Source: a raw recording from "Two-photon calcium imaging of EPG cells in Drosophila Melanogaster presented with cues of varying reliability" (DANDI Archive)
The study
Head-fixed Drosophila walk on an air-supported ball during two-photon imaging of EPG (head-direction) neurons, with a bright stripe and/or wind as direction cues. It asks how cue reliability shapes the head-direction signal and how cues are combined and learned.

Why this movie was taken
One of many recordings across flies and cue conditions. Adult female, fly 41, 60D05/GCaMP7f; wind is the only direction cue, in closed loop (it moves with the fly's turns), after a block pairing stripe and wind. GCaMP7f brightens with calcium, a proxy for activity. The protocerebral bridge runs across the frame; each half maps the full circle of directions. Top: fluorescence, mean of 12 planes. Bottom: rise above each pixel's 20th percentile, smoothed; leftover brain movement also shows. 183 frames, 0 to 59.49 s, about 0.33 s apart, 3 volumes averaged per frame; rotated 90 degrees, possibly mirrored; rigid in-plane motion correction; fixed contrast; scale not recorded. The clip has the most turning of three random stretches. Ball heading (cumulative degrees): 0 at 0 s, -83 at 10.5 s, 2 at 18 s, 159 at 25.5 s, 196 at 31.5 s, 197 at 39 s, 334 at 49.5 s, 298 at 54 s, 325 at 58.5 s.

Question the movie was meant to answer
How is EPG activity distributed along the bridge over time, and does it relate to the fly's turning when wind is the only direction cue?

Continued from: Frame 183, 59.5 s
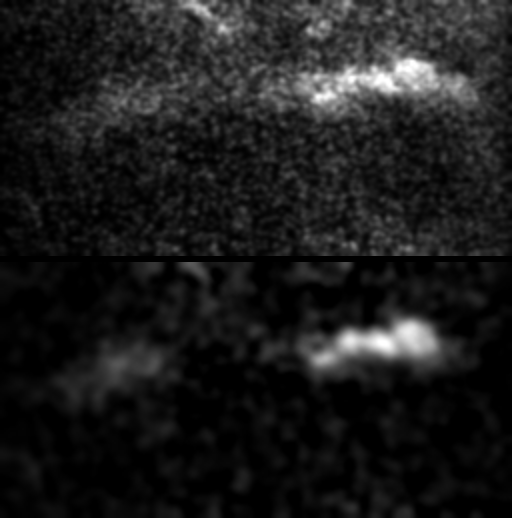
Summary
EPG neurons hold heading as a bump of activity, copied in each half of the bridge. In other work, recurrent excitation and inhibition confine the bump, PEN neurons shift it during turns, and ring neurons anchor it to cues. Here the bump starts over the middle and medial glomeruli of the brighter half (0 s), drifts laterally until about 10.5 s as heading falls to -83 degrees, and returns by 15 to 18 s as heading comes back to 2. After a brief slip backward at 21 to 22 s it sweeps to the midline by 23.5 s and reappears at the brighter half's lateral tip, with its copy in the other half's medial glomeruli. It pauses there with the heading, steps once more near 31 s, and stays, dimming, until 38.6 s while heading is fixed near 196. It then moves on through mid-half (45.4 s), completing a circuit near 49.7 s as heading reaches 334. Small reversals follow those of the fly, and at 59.5 s activity again spans middle and medial glomeruli. PEN drive probably produces these shifts, but neither PEN neurons nor inhibition were imaged.

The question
EPG activity forms one broad bump per half, and the two copies move together almost perfectly. Its position follows turning closely: over 4.5 s steps, bump and heading changes correlate at 0.87 with a slope near 1 (about one glomerulus per 45 degrees). The same headings bring back the same pattern a circuit later, as at 44.5 s and about 11 s, both near -80 degrees. The offset is not exact: it varies by some 27 degrees (standard deviation) and briefly by up to 60. The evidence is limited by heading readings every 1.5 s and one clip chosen for turning. Because wind turned with the fly, the movie cannot separate wind from self-motion, or show learning from the earlier pairing. In other work the bump also follows turning in darkness, with drift [PMC5440168; PMC12724720], so tracking alone does not prove that wind anchors it.

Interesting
1. Both copies lose about a third of their rise from 31 to 38.6 s while heading is fixed, then brighten by 39.6 s as the bump begins to move. In this fly's stripe recording the bump also fades by more than half during a long fixed heading and recovers with turning, and bump amplitude is known to rise with rotational speed [PMC9729112]. I am fairly sure of the link to not turning. Structures outside the bridge dim by about a tenth too, so focus may add a little. Compare bump amplitude with forward and turning speed, using a calcium-insensitive marker.

2. As the fast turn begins at 21 to 22 s, the bump slips back in both halves, spreads and briefly shows two humps, then catches up within a second. Old and new positions may compete when the turn outruns the network, or the fly may have jerked back between readings. Confidence is moderate that it happened, low about the cause. Align many turn onsets to ball velocity at full frame rate.

3. Near its medial limit (49.7 and 57.5 s) the bump runs up to a glomerulus ahead of where earlier headings placed it, yet at its lateral end (44.5 and 54.3 s) it matches. Self-motion updating may overshoot when cues are weak, but the bump's width and uneven glomeruli make confidence low. Fit bump velocity against continuous ball velocity, then repeat with wind off or abruptly rotated; a jump with the wind would show anchoring.

